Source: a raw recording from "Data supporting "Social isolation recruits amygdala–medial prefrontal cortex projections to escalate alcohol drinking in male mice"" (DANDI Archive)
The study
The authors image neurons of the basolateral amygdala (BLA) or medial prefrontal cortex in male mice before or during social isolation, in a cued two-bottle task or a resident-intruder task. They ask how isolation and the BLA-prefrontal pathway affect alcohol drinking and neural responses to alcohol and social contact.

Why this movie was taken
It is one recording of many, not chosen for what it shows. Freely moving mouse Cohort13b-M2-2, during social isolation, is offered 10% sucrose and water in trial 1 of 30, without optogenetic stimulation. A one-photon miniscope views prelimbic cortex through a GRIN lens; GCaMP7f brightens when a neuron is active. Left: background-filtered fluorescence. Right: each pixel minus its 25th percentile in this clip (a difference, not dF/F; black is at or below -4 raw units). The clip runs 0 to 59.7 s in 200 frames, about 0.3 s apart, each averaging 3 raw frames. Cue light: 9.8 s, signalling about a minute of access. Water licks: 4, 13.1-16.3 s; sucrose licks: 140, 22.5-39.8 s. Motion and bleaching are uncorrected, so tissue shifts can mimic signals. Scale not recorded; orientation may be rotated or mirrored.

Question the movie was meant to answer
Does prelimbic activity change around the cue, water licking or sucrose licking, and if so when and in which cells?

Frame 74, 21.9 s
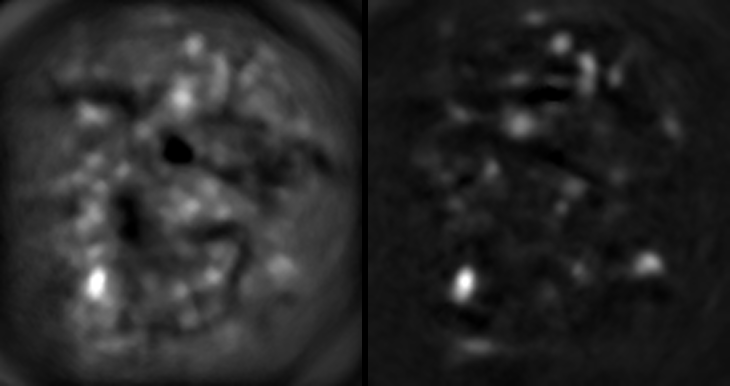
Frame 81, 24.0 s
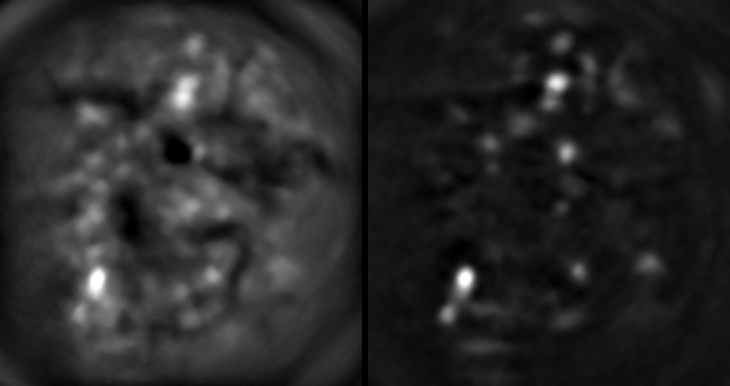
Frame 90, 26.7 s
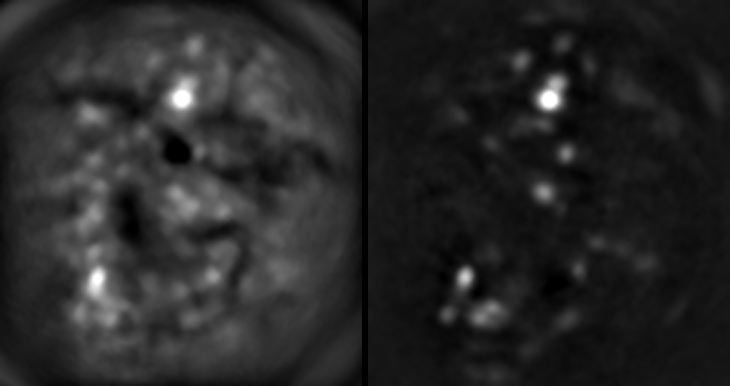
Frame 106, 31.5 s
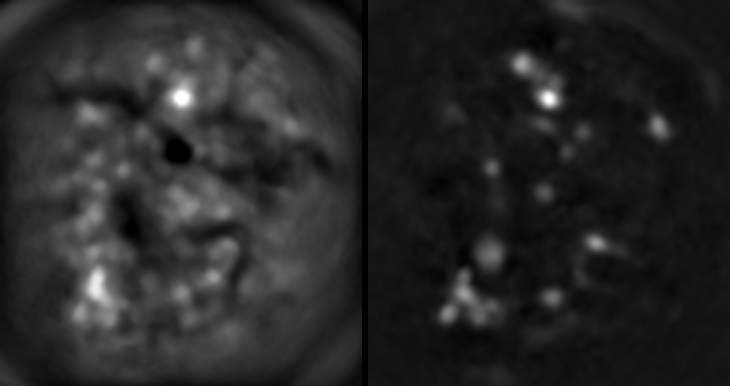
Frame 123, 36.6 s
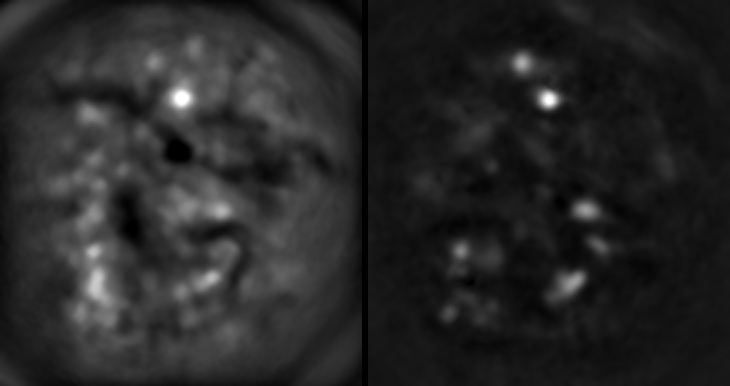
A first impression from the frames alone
The group active at sucrose onset seems to reassemble about 30 s later without licking. Seen: around 23.7-25.5 s these five positions are bright together. Four of them are bright again by 53.1-54.3 s, and the vessel-bordering one joins by about 55 s, at matching positions. The upper cell above the vessel rises first both times (about 21.6 and 51.6 s), the left-central cell follows, and the vessel-bordering cell comes early in the first episode but last in the second. The strong drinking recruit joins only the first. The notes used single recurrences as evidence against sucrose responses and did not consider joint recurrence. Inference: a recurring assembly, perhaps a replay-like or motivational state rather than a sucrose code. Chance is a serious alternative, because the lower-left and upper-edge cells are active often and the five were chosen after looking.

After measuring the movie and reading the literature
Sucrose-onset cells firing again fits chance overlap
A few brain cells active as a mouse began drinking sugar water were active again half a minute later, but only 5 of 21 such cells returned, about as many as independently firing cells would give, so this one-minute clip does not show a returning group.

The claim is that prelimbic cells active as the mouse starts sucrose come back together about 30 s later, after licking has ended. The deciding tests, co-activation over the 30 trials and alignment to spout visits on video, cannot be run here. What can be asked is whether the cells fire twice and whether the overlap exceeds that of independent cells.

Four of the five named cells do fire in both windows. After registration (shifts at most 0.35 px), they show compact transients at nearly the same places. Half-rise times for upper-edge, upper, left-central and vessel-bordering cells are 20.9, 22.5, 23.7 and 23.5 s, then 52.4, 52.7, 52.8 and 54.75 s. The strong drinking cell joins only the first, as the reader said. The fifth, lower-left, rose at 48.15 s and was decaying. The upper cell does not lead, and some of the group begins before the first recorded sucrose lick.

The comparison must include cells that did not catch the eye. With a detector that catches the faint upper-edge rise, 21 of 86 brighter components had an onset in the first window, 15 in the second and 5 in both; 3.3 are expected after independent shifts (p 0.22). Nine detector settings gave p 0.06-0.33. Shifted data nearly always hold some pair of 4.8 s windows sharing as many cells. Population vectors in the two epochs correlate at 0.15-0.27, ordinary once any distant pair may be chosen for 86 or 59 components (p 0.34-0.79); a second cell-picking agreed.

Some results go the other way. For this pre-picked pair, correlations beat shifts (p 0.002-0.05); the loosest, 127-component set is borderline even after search correction (0.042-0.054); overlap among the brightest 59 reached p 0.04, or 0.015 with the missed cell forced in; and the hand-picked five alone look improbable (0.4-1.7%). The faint set also has excess long-lag overlap elsewhere in the clip. A small behaviour-linked subset therefore remains possible (about 19%).

In the same mouse's earlier session only 1 of 6 mapped sites, the vessel-bordering one, fires at the first sucrose bout, and the group does not return at the second. Cell identity there is inferred.

I conclude that the return is not distinguishable from chance overlap in this one clip (about 75%). Replay or motivation is untested as a cause and has no support. The source passages read analyse mean responses around bouts. The nearest paper opened, PMC8545395, already describes prefrontal assembly reactivation between trials with spikes and many trials.

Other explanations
1. A small behaviour-linked subset (upper-edge, upper, left-central, perhaps vessel-bordering), e.g. approach, posture or spout checking (about 19%). For: three second-epoch onsets within about 0.4 s; some first-epoch onsets precede licking; pre-picked p values are low. Against: the first-epoch onsets span about 2.8 s, and the set does not fire together at sucrose onset in the same mouse's other session. Cause untested.
2. Replay-like or motivational assembly reactivation (about 3%). Against: 16 of 21 first-window cells do not return, order and lag are not conserved. Spike-timescale replay cannot be seen at 0.3 s sampling.
3. Motion, focus, averaging or display artefact creating the transients (about 3%). Against: shifts of at most 0.35 px, compact rise maps, different onset times per cell, same transients in the left panel without baseline subtraction. The percentile subtraction exaggerates rises but does not create them; averaging 3 frames blurs onsets to 0.3 s; 8-bit clipping affects the brightest cells. One-photon light spread and over-split components could make neighbours look co-active. The one-minute excerpt is the main limit: it leaves few events for a recurrence test.

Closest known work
PMC8545395 (passages opened), the nearest: task-related prefrontal assemblies reactivate between trials in appetitive conditioning in mice. Same: a task group recurring outside reward. Differs: silicon-probe spikes, assemblies defined over many trials, tied to hippocampal ripples. Nothing is left as new here, because joint recurrence beyond chance is not shown.
PMC3622888 (passages opened): rat, mostly prelimbic, units change around initiation of consumption. Differs: no later reassembly in the passages read.
PMC8277349 (not opened; abstract only): dmPFC ensembles with specialised sucrose and cue information in mice.
PMC13633117 (source, passages opened): same data, mean bout responses.

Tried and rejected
- First population-vector null was wrong: after circular shifting, first and last frames become neighbours and inflate the global null to about 0.97. Fixed in a check by excluding wrap-adjacent pairs; a check's global correlation p values are discarded.
- First onset detector missed the first upper-edge rise and so undercounted the overlap (4). A check repeats the test with three detectors, three brightness cut-offs, a wider first window and the cell forced in.
- Demixing gave 173 seeds, over-split; 165 after merging, 127 selected; cut-offs of 12, 20 and 30 units and a second peak-picking pipeline were compared.
- Permuting only the chosen five gives small p values; not taken as evidence because the five were picked from what was seen.
- Cross-session matching: r 0.79 on median images; maximum projections agree less (0.30) but peak at the same offset. Cell identity is inferred.
- Recurrence across two sucrose bouts in rec_16131727: population correlation only 0.02 (traces) and 0.10 (rises).
- Side result, not pursued: the vessel-bordering site fires at first sucrose onset in both sessions (in rec_16131727 the rise begins about 19.2-19.5 s after a lick at 18.9 s; nearest riser 3.3 px away, area chance 0.3-0.8%). One trial each, six sites checked, no firing at the second bout, and it fires without licks in the main movie.

